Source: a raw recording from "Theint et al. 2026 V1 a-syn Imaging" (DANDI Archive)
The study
Lewy body dementias involve alpha-synuclein aggregates in cortical neurons and impaired visual perception. Thy1-jRGECO1a mice were injected in primary visual cortex (V1) with alpha-synuclein pre-formed fibrils, which seed aggregates, or a control solution, then imaged awake through a cranial window over the following months.

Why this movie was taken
It is one of many recordings collected to compare neuronal activity between treatments and over time; it was not picked for what it shows and may be uneventful. The mouse is awake and head-fixed before a black screen, with no visual stimulus, 4 months after injection; the file does not say which injection. Two-photon imaging, upper layers of V1. jRGECO1a, a red calcium indicator, brightens in neurons and their processes when they fire; it does not report aggregates. Left: fluorescence. Right: the same field as rise above each pixel's 30th percentile in this clip, black 0% to white +67%; faint flickering grain is photon noise. Pixels 1.1 µm, each panel about 410 µm wide. A 59.6 s excerpt (raw frames 1153-1752 of 3000, 10 Hz), four averaged per frame, 0.4 s apart, so fast events are blurred. Sideways motion was aligned; motion in depth and bleaching were not corrected.

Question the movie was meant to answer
How much spontaneous activity is there in this field, where and when does it occur, and is it isolated or shared between places?

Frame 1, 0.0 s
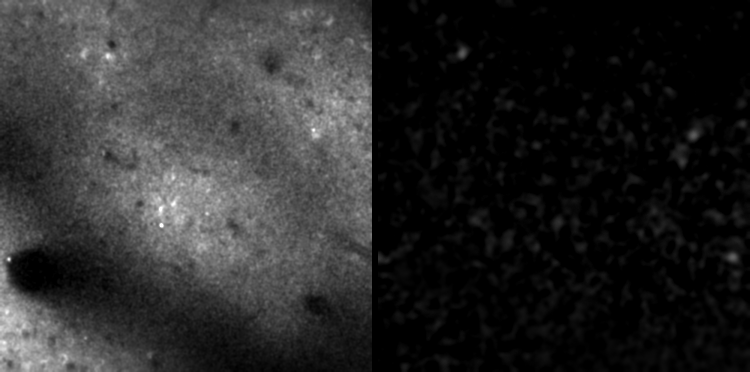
This is upper-layer V1 in an awake mouse, where pyramidal neurons connect through a dense neuropil of dendrites, axons and synapses. Action potentials open voltage-gated calcium channels, and jRGECO1a brightens as it binds the calcium that enters; the signal typically outlasts the spikes by several hundred milliseconds. Even without a visual stimulus, V1 neurons are driven by recurrent input, by thalamic input and by changes in arousal or movement. Alpha-synuclein aggregates might alter that drive, but whether this animal received fibrils is unknown, and the indicator would not show aggregates. The recording therefore asks how often cells fire spontaneously, and whether they fire alone or together.

The labelled tissue here is mostly a continuous haze of neuropil with small bright puncta, probably processes or small parts of cells, and few clearly outlined somata. Broad dark bands are probably the shadows of overlying blood vessels, which absorb light and hide activity beneath them; the small dark holes may be vessels in cross-section or unlabelled cell bodies.

At this moment the network is quiet. Only a few small, widely separated spots rise modestly above their baseline, consistent with weak or decaying local calcium signals, while the surrounding neuropil shows no shared rise beyond photon noise.

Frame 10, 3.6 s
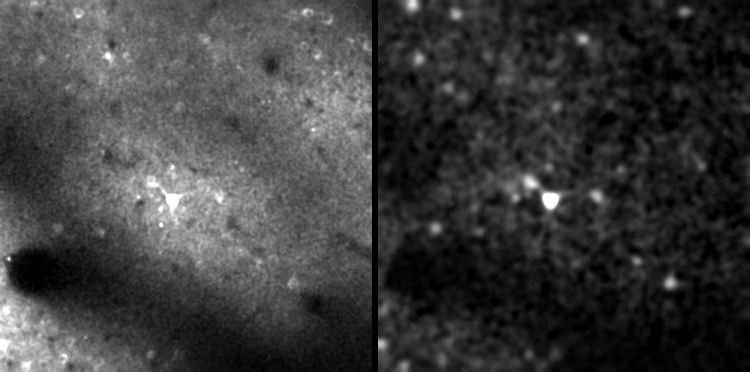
One neuron near the middle of the field fires in two episodes, and a neuron in the far upper corner fires between them. The central soma, indistinct at first, is strongly lit at 0.8 to 1.2 s, fades almost to baseline by 1.6 s, rises weakly at 2.0 to 2.4 s and surges again at 3.2 to 3.6 s. Such a decay fits calcium being cleared after a short burst, and the renewed, sustained rise probably reflects more spikes. The triangular body with processes leaving its corners suggests a pyramidal cell, the main type labelled in Thy1 lines (PMC6181368). The far-corner neuron is brightest from 2.0 to 2.8 s, while the central cell is weak, so strong output passes between distant cells.

Other cells join in changing combinations: one above the central neuron is active at 0.8 and 3.2 s, while at 3.6 s about a dozen close neighbours and scattered distant cells light up as the neuropil rises to about 8% above baseline. That suggests partly shared drive, perhaps a change in arousal. Small inert puncta keep their contrast, so a large depth shift is unlikely, and the processes probably show because calcium has risen in them. The earlier scarcity of somata partly reflected silence, since cells become outlined when active.

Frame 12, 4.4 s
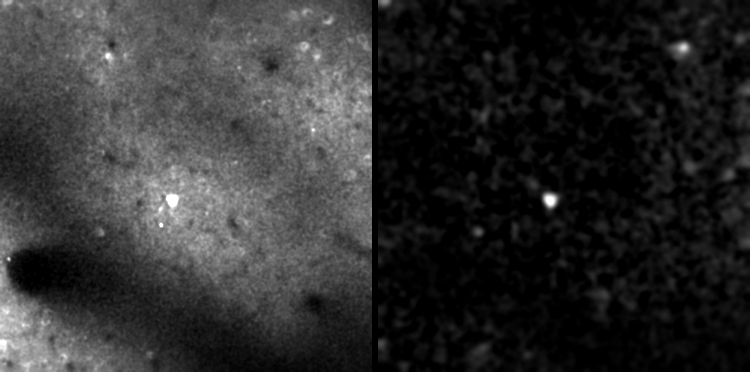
The shared episode ends while the central neuron probably keeps firing. Its close neighbours have dimmed by 4.0 s and are almost at baseline by 4.4 s, and the broad neuropil rise falls from about 7% to 2% above baseline. The central soma stays at the top of the scale throughout, although its lit area shrinks and its processes vanish. In other Thy1-jRGECO1a mice the signal halves within about 110 to 180 ms (PMC6181368), so a plateau lasting 0.8 s points to continued spikes more than slow clearance, although clipping could hide a partial fall. Thin dendrites generally clear calcium faster than a soma because they have more membrane per volume, which may be why the processes disappear first. Inert puncta hold their contrast, so depth motion is an unlikely cause of either loss.

The active set also turns over: several spots above the neuron appear at 4.0 s, one of them a cell that was active at 3.2 s, and a ring-like cell in the far upper corner lights up then and stays lit at 4.4 s as the rest falls silent. Its late, separate timing points to local input rather than the earlier shared drive.

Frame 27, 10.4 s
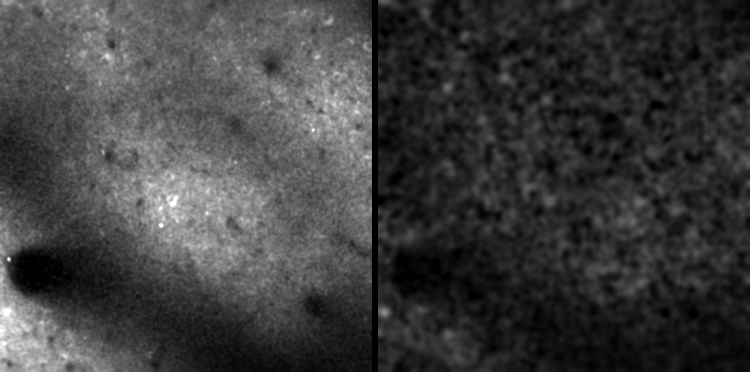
The network swings abruptly between near-silence and weak, field-wide neuropil activity, with few strongly firing somata. The central neuron fades through 4.8 and 5.2 s and reaches baseline by 5.6 s. Its signal drops by only about a third between 4.8 and 5.2 s, slower than jRGECO1a clears in other Thy1 mice (PMC6181368), so a few late spikes probably continued. At 6.0 s a neuron toward the far upper edge fires strongly and is gone by 6.4 s.

The neuropil then rises to 7 to 9% above baseline at 6.4 to 7.2 s and drops to about 9% below it within one frame at 7.6 s. It stays low through 9.2 s apart from a partial return at 8.4 s, and is up at 9.6 s, down at 10.0 s and up again at 10.4 s. These swings probably reflect summed activity in many dendrites and axons; in V1, stimulus-independent neuropil fluctuations are coherent over at least 200 µm (PMC5519560). Inert puncta keep their contrast in the troughs, which argues against dimming or lost focus, but a small bright bar appears at the vessel margin each time, so slight movement may accompany them.

Other firing is brief: a spot beyond the large vessel rises at 8.4 s, and the far-corner neuron of 2.0 to 2.8 s flashes at 9.6 s and is gone by 10.0 s.

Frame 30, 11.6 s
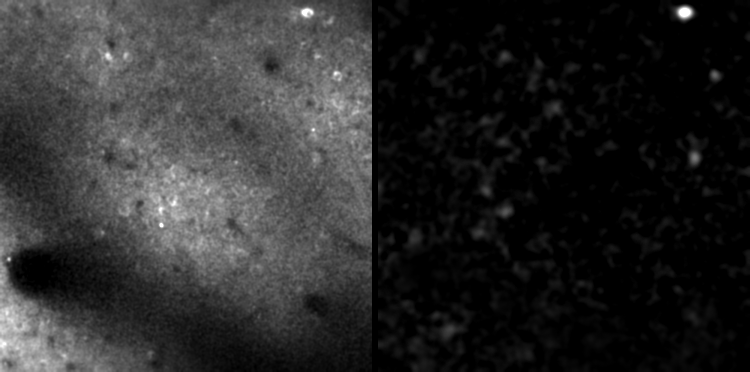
The shared neuropil rise ends just as one neuron fires strongly, so summed network activity and single-cell output come apart here. The neuropil is still raised at 10.8 s, patchier at 11.2 s and near baseline by 11.6 s. At 11.2 s a small cell beside the large vessel lights up alone, then is gone 0.4 s later, which fits a few spikes.

At 11.6 s a different neuron, at the edge of the field near the earlier ring-like cell, goes from unremarkable to saturating the scale within one frame, probably a burst. A few distant cells rise only weakly, so any shared drive to somata is slight.

The fine structure of the resting tissue and the contrast of inert puncta do not change between 10.8 and 11.6 s. The neuropil fall and the edge neuron's isolated rise are therefore more likely to be real changes in calcium than a shift of focus.

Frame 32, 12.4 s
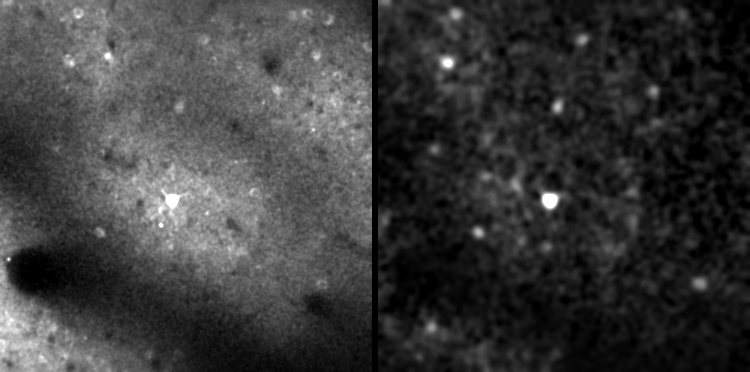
The shared state described at 3.6 s partly returns: the central pyramidal neuron fires strongly again, together with scattered cells and a mild, broad neuropil rise. Its soma is partly raised at 12.0 s and saturates the scale by 12.4 s, which fits a few spikes growing into a burst. Meanwhile the edge neuron fades at 12.0 s and is back near baseline by 12.4 s, so the two bursts follow one another and strong output passes between distant cells.

About eight other cells rise only at 12.4 s, most strongly one toward the upper corner on the vessel side, as the neuropil reaches about 7% above baseline. This suggests common drive, perhaps arousal or recurrent input. Many of them appear as rings, as expected when an indicator excluded from the nucleus brightens in the cytoplasm. Inert puncta and the resting structure are unchanged, so these outlines probably mark activity rather than cells moving into focus, although the weakest co-activations are close to the noise.

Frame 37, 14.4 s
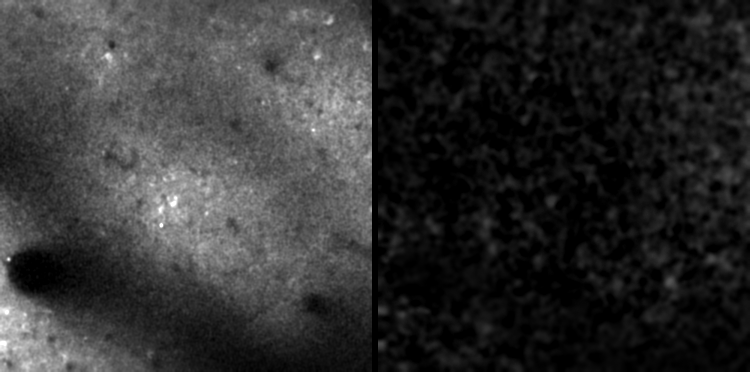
The shared episode dissolves cell by cell, leaving the central pyramidal neuron active almost alone. The neuropil rise halves by 12.8 s and then lingers at 2 to 4% above baseline through 14.4 s, finally favouring the side away from the vessel shadow. The upper cell on the vessel side stays bright at 12.8 s and the cell above the central neuron rises slightly further; both have nearly vanished by 13.2 s. The central soma saturates the scale until 13.6 s, drops by about half by 14.0 s and is near baseline by 14.4 s. A plateau of more than a second is far longer than jRGECO1a clearance in other Thy1 mice (PMC6181368), so it probably fired a longer train than its partners. Common input may thus have recruited several cells without setting how long each fired.

A small group beyond the large vessel, with one spot strong at the field edge, lights up at 13.6 s and dims by 14.0 s, suggesting separate local drive.

At rest, the central cell shows small bright puncta that do not flicker with activity, possibly indicator accumulated in lysosomes, as reported for jRGECO1a elsewhere (PMC4846379, PMC6181368); they are not evidence of alpha-synuclein.

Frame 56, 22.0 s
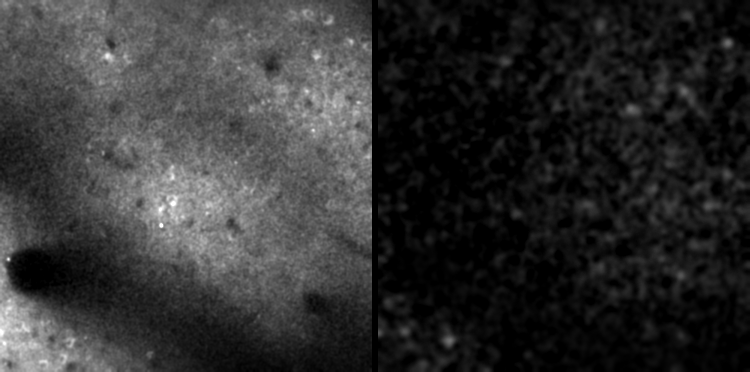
Cortical activity takes two forms here: a brief, sparse ensemble of strongly firing neurons, then a weak neuropil rise with little somatic output. From near-silence at 15.6 s, a cell about 50 µm from the central pyramidal neuron, toward the vessel, fires first at 16.0 to 16.4 s. The central neuron follows, active at 16.8 s and strongest at 17.2 s, while cells by the large vessel, beyond it and toward the far upper corner peak at 16.8 s. Their spread across the field suggests common drive rather than one local cluster, while the changing partners argue against a fixed ensemble. Several appear as rings, as expected for an indicator excluded from the nucleus. By 17.6 s nearly all have faded.

At 19.6 s one cell below the central neuron fires almost alone during a dip in neuropil, so isolated firing needs no visible shared rise. The neuropil then rises broadly, to about 5 to 7% above baseline at 20.8 to 21.2 s, and persists mainly on the side away from the vessel shadow at 22.0 s, with only weak somatic spots. This probably reflects distributed input or weak activity in many processes, though blood-volume changes could contribute.

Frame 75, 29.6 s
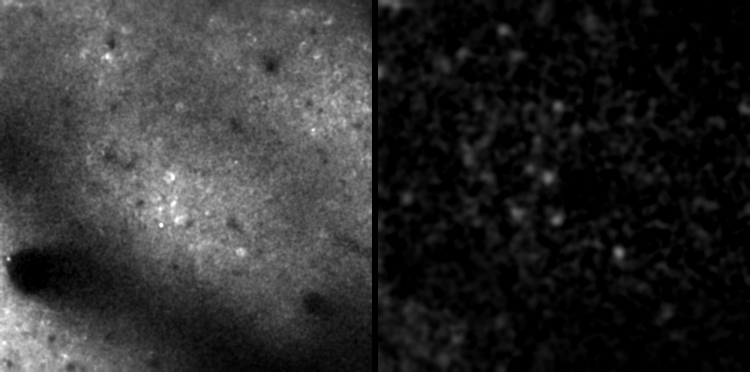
Activity again passes between different small sets of cells, interrupted by two brief field-wide lulls. At 23.6 s three or four cells around the centre rise together. At 24.4 s two neighbouring ring-shaped neurons toward the far upper edge fire strongly, along with a more distant cell on the other side of the field. By 25.6 s all three have faded and different cells have taken over, chiefly one near the opposite upper corner and one close to, but distinct from, the pair.

By 27.2 s nearly all somata and neuropil are silent. The neuropil then rebounds to 6 to 7% above baseline at 27.6 to 28.0 s, when one neuron of the earlier pair and another about 195 µm away fire strongly, and it collapses to 8% below baseline at 28.4 to 28.8 s. The pair's other member does not rejoin, so the two neighbours are not locked together. The network thus switches off, on and off within two seconds, which fits withdrawal and return of shared drive. Inert puncta keep their contrast in these lulls, so loss of focus does not explain them, although blood-volume changes remain possible.

At 29.6 s several cells around the centre rise moderately, and the weak neuropil signal slightly favours the side nearer the vessel shadow, reversing its earlier bias. Shared input may therefore shift between regions.

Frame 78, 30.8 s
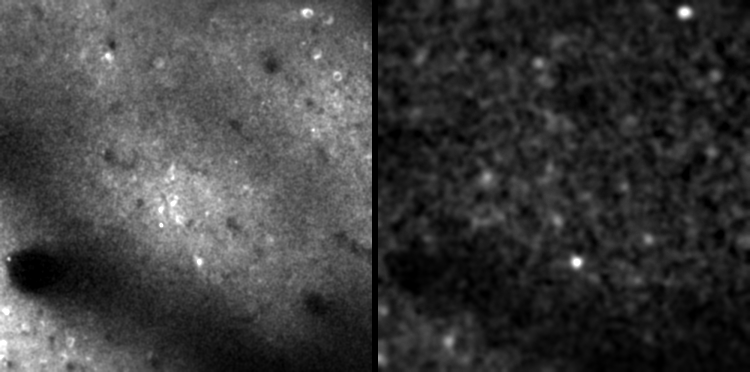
The network moves from a weak phase into a new shared episode in which two distant neurons fire strongly together. The moderate cells of 29.6 s are almost all gone by 30.0 s, while the neuropil barely changes and still slightly favours the vessel side. Somatic and neuropil signals therefore need not fall together, and loss of the cells alone fits calcium clearance after a few spikes.

At 30.4 s a different set appears, led by a neuron beside the large vessel shadow, with a weaker one near the far upper corner. Both strengthen by 30.8 s, about 300 µm apart, while the neuropil rises to about 9% above baseline across most of the field. This timing fits common drive, perhaps arousal, better than a local cluster, but one coincidence cannot exclude chance.

Other cells remain weak, and a ring-shaped one left of centre fades by 30.8 s. The growing signal in the two strong neurons favours repeated spikes.

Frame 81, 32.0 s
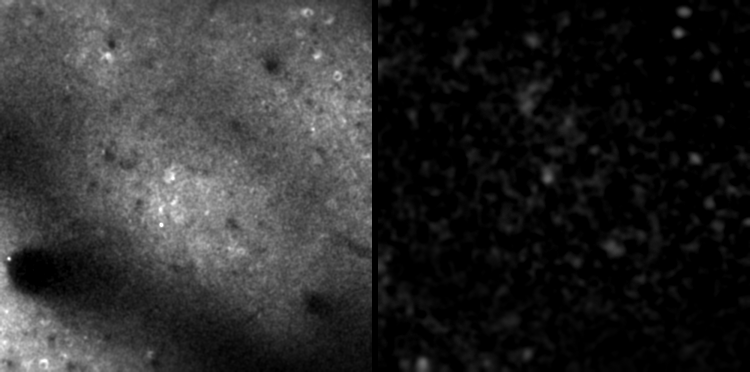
The shared episode breaks up cell by cell, and its somatic bursts end before the neuropil rise does. By 31.2 s the neuron beside the vessel shadow is almost back to baseline and its far-corner partner has dimmed by about half, while a ring-shaped neuron on the opposite side of the centre fires strongly and is gone by 31.6 s. A few moderate spots then appear near the centre and toward the far side. The neuropil stays mildly raised through 31.6 s and returns to baseline across the field by 32.0 s, so low-level input probably continued while individual cells responded briefly and in turn.

Near-complete loss within 0.4 s is expected once spiking stops: in other Thy1-jRGECO1a mice the signal halves in about 110 to 180 ms (PMC6181368). Inert puncta keep roughly constant contrast, so the fall is unlikely to be a shift of focus. The growing signals at 30.8 s therefore still read best as repeated spikes, and the handover between cells as a real change in who is firing.

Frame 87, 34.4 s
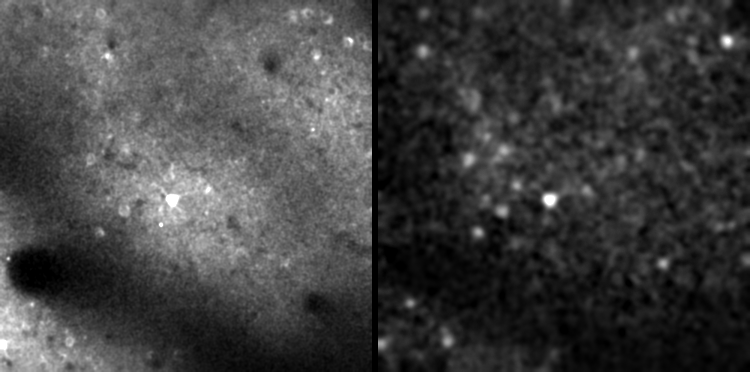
The network falls into a lull, then recruits its widest ensemble since 3.6 s. A far-upper-corner neuron flashes at 32.4 s with a slight neuropil rise. By 32.8 s the neuropil is quiet except toward the upper corner on the vessel side. Another far-upper-corner neuron is active from 32.8 s and strongest at 33.2 s, when a ring-shaped cell beyond the centre and one in the vessel-side upper corner fire briefly; all are dim or gone by 33.6 s. A few scattered cells can thus fire during a lull in shared activity.

Two cells lead the recovery at 34.0 s: one beside the vessel shadow, and weakly, one near the opposite edge. By 34.4 s the edge cell is bright, the central pyramidal neuron goes from baseline to saturation with its processes lit, and roughly ten others rise, including cells beyond the vessel, as the neuropil reaches about 11% above baseline. Such abrupt, distant recruitment suggests common drive, probably arousal or recurrent input. The central neuron has now burst in several shared episodes with varying partners, so it may be especially responsive to that drive. Inert puncta and resting structure are unchanged, so a shift of focus is an unlikely cause.

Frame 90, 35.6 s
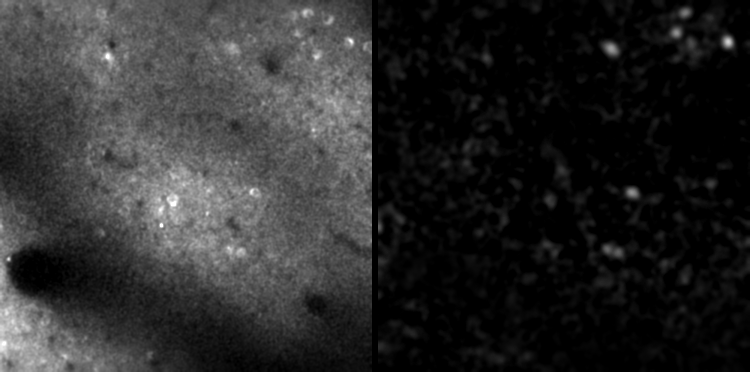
The widespread ensemble breaks up over about 1.2 s, and a different small set of neurons is bright as the neuropil falls back to baseline. The central pyramidal neuron stays saturated with its processes lit at 34.8 s, still strong at 35.2 s, and is almost at baseline by 35.6 s. It again outlasts most partners: the cells beyond the vessel have mostly dimmed by 34.8 s and its neighbours on the vessel side by 35.2 s. Sustained spiking is the likelier reason, because its signal falls by about two thirds in a single frame once it starts to clear.

A ring-shaped neuron beyond the centre brightens at 35.2 s and persists, joined at 35.6 s by several cells toward the far upper corner, where the edge cell dims and recovers. They may share local input. The rings look crisp because the neuropil between them has dimmed, and the central soma looks hollow because its signal is no longer clipped and the indicator stays out of the nucleus. Inert puncta and resting structure do not change, so a depth shift is not needed to explain the turnover.

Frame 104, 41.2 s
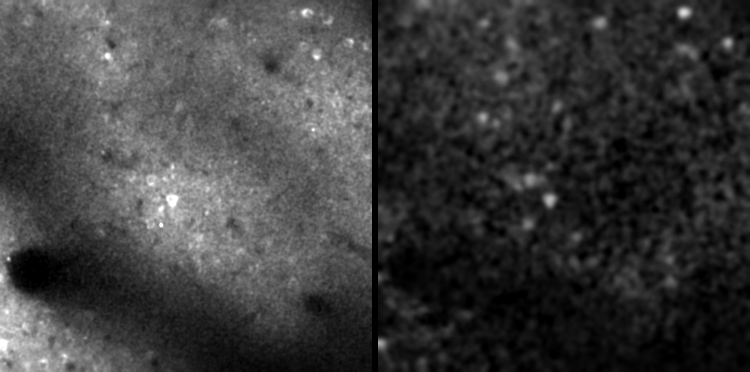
The network swings from the lull at 35.6 s into raised neuropil activity, falls into a deep trough at 39.6 to 40.0 s, and then enters a new shared rise. At 36.4 s a neuron beside the large vessel shadow fires strongly, as does a cell about 25 µm above the central pyramidal neuron while the central cell itself is silent, so even close neighbours are not locked together. By 37.6 s both have faded. A far-upper-side neuron is lit from 36.4 to 38.4 s, far longer than jRGECO1a takes to clear in other Thy1 mice (PMC6181368), so it probably kept spiking.

The neuropil drops from 5% above baseline at 38.8 s to 10% below it at 39.6 to 40.0 s, with almost no active somata, and is 5% above again at 40.4 s. Inert puncta keep their contrast, which favours a real lull, although the bright bar at the vessel margin reappears, so slight movement may accompany it.

The central neuron and the same close neighbour are active at 40.4 s. At 40.8 s the central cell saturates the scale, as at 34.4 s, together with two far-upper-corner neurons, and by 41.2 s it has declined while others beside it join in. Its peak is as high as before but briefer, suggesting a shorter burst. The neuropil is strongest in the upper quarter on the vessel side.

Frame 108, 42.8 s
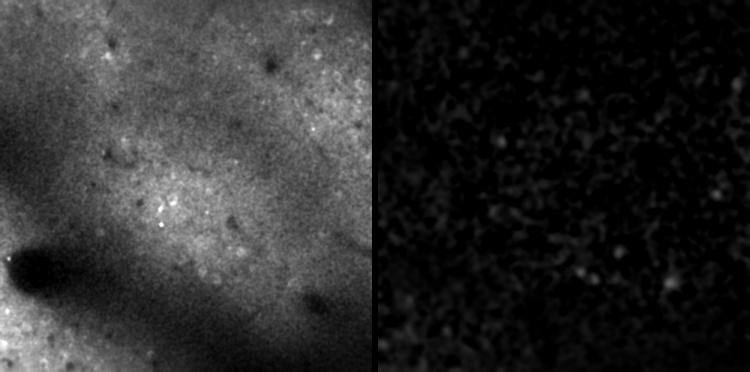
The shared episode hands its strongest output to a new neuron, then the whole network drops into a lull. The central pyramidal neuron has almost cleared its signal by 41.6 s, just as the neuropil rises more evenly across the field. A neuron roughly 90 µm away, toward the large vessel shadow, fires strongly at the same time. It saturates the scale at 42.0 s, joined by one or two cells toward the far edge, so shared input does not recruit the central cell every time, even within one episode.

The neuropil collapses by 42.4 s, while this neuron fades in steps, moderate at 42.4 s and faint by 42.8 s. That graded tail fits calcium being cleared after a burst better than the neuron abruptly leaving focus, although a small depth shift may have sharpened the neuropil fall. Only weak spots remain at 42.8 s, mostly beside the vessel shadow, probably residual calcium or minor local firing.

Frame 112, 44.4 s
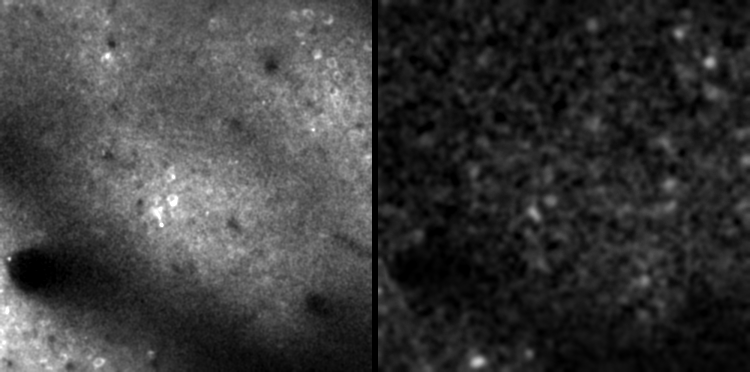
The network leaves the lull through a mild, field-wide neuropil rise to about 7% above baseline, with brief firing passing between small sets of neurons rather than one strong ensemble. At 43.2 s two cells about 180 µm apart, one on each side of the central pyramidal neuron, peak together as the neuropil lifts, then are faint or gone by 43.6 s, which fits a few spikes each. One of them is the neuron that burst at 42.0 s, so it can be recruited twice within about a second with different partners. Both were already weakly raised at 42.8 s, so some of the spots I attributed to residual calcium or minor local firing may have been the start of this activity.

A cell nearer the vessel shadow is active at 43.6 s. By 44.0 s somata are nearly silent while the neuropil signal persists, suggesting input without much spiking. At 44.4 s the central neuron and a close, triangular neighbour rise modestly, with cells in the far upper corner and one, stronger, beyond the vessel. Such spread suggests common drive. Inert puncta and resting structure are unchanged, so the sharper cell outlines probably reflect calcium rather than focus.

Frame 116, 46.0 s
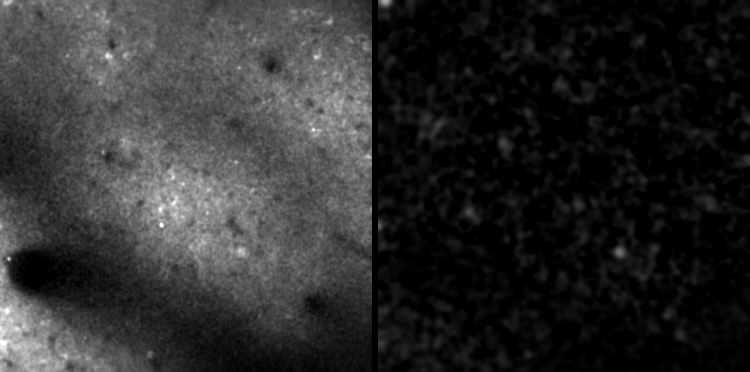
The shared episode building at 44.4 s peaks, then dissolves into a lull within about 1.2 s. At 44.8 s the neuron beyond the vessel saturates the scale as a far-upper-corner neuron more than 400 µm away brightens strongly. Several cells between them join and the neuropil rises to about 10% above baseline, which fits common drive. The central pyramidal neuron drops out, having already returned to baseline, while two of its close neighbours are active, so it is not recruited by every shared episode. In the far corner, one cell brightens as its neighbour fades, so even local partners are not locked together.

By 45.2 s most of these cells are lost, while a ring-shaped neuron lower on the far-corner side is active and the neuropil now favours the upper side nearest the vessel shadow. Resting structure is unchanged in every part of the field, so the turnover and this bias are more likely to reflect firing and uneven shared input than a tilt of the tissue. Neuropil fades through 45.6 s and is nearly silent by 46.0 s, leaving one weak cell beyond the centre.

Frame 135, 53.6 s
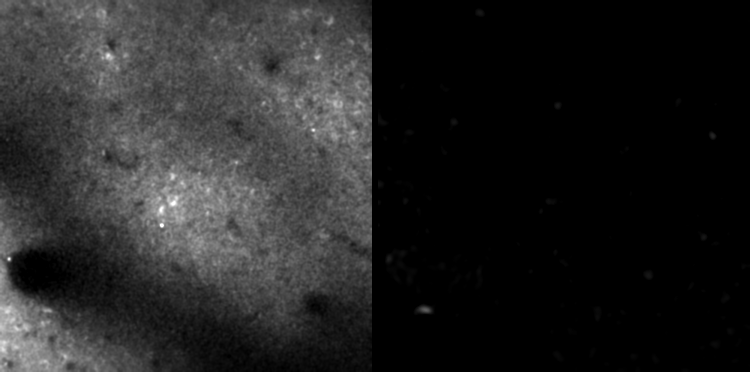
Strong firing passes through several local groups before neuropil activity collapses across the whole field. At 47.2 s a cluster of cells lights up in the upper corner on the vessel side, with local neuropil, while the opposite side is dark; inert puncta are unchanged, so local drive is likelier than tilt. At 48.4 s a neuron beyond the vessel saturates with a process lit, as a far-upper-corner neuron about 500 µm away fires. Both are active again at 50.0 to 50.4 s, which makes chance less likely and favours common drive.

From 50.8 to 52.0 s inert puncta across the field lose about a fifth to a quarter of their contrast while overall fluorescence holds, so the tissue probably shifts in depth and weak spots are unreliable. Several far-corner neurons fire strongly at 51.2 s. A cell above the centre is bright then and still at 52.4 to 52.8 s after focus returns, from repeated or continued firing. At 52.4 s a neuron beside the vessel shadow saturates and the neuropil favours that side, and the central pyramidal neuron bursts at 52.8 to 53.2 s.

At 53.6 s that burst has cleared and the neuropil falls to 9% below baseline within one frame. Inert puncta keep full contrast, so this is probably a real lull, although the bright bar at the vessel margin suggests slight movement.

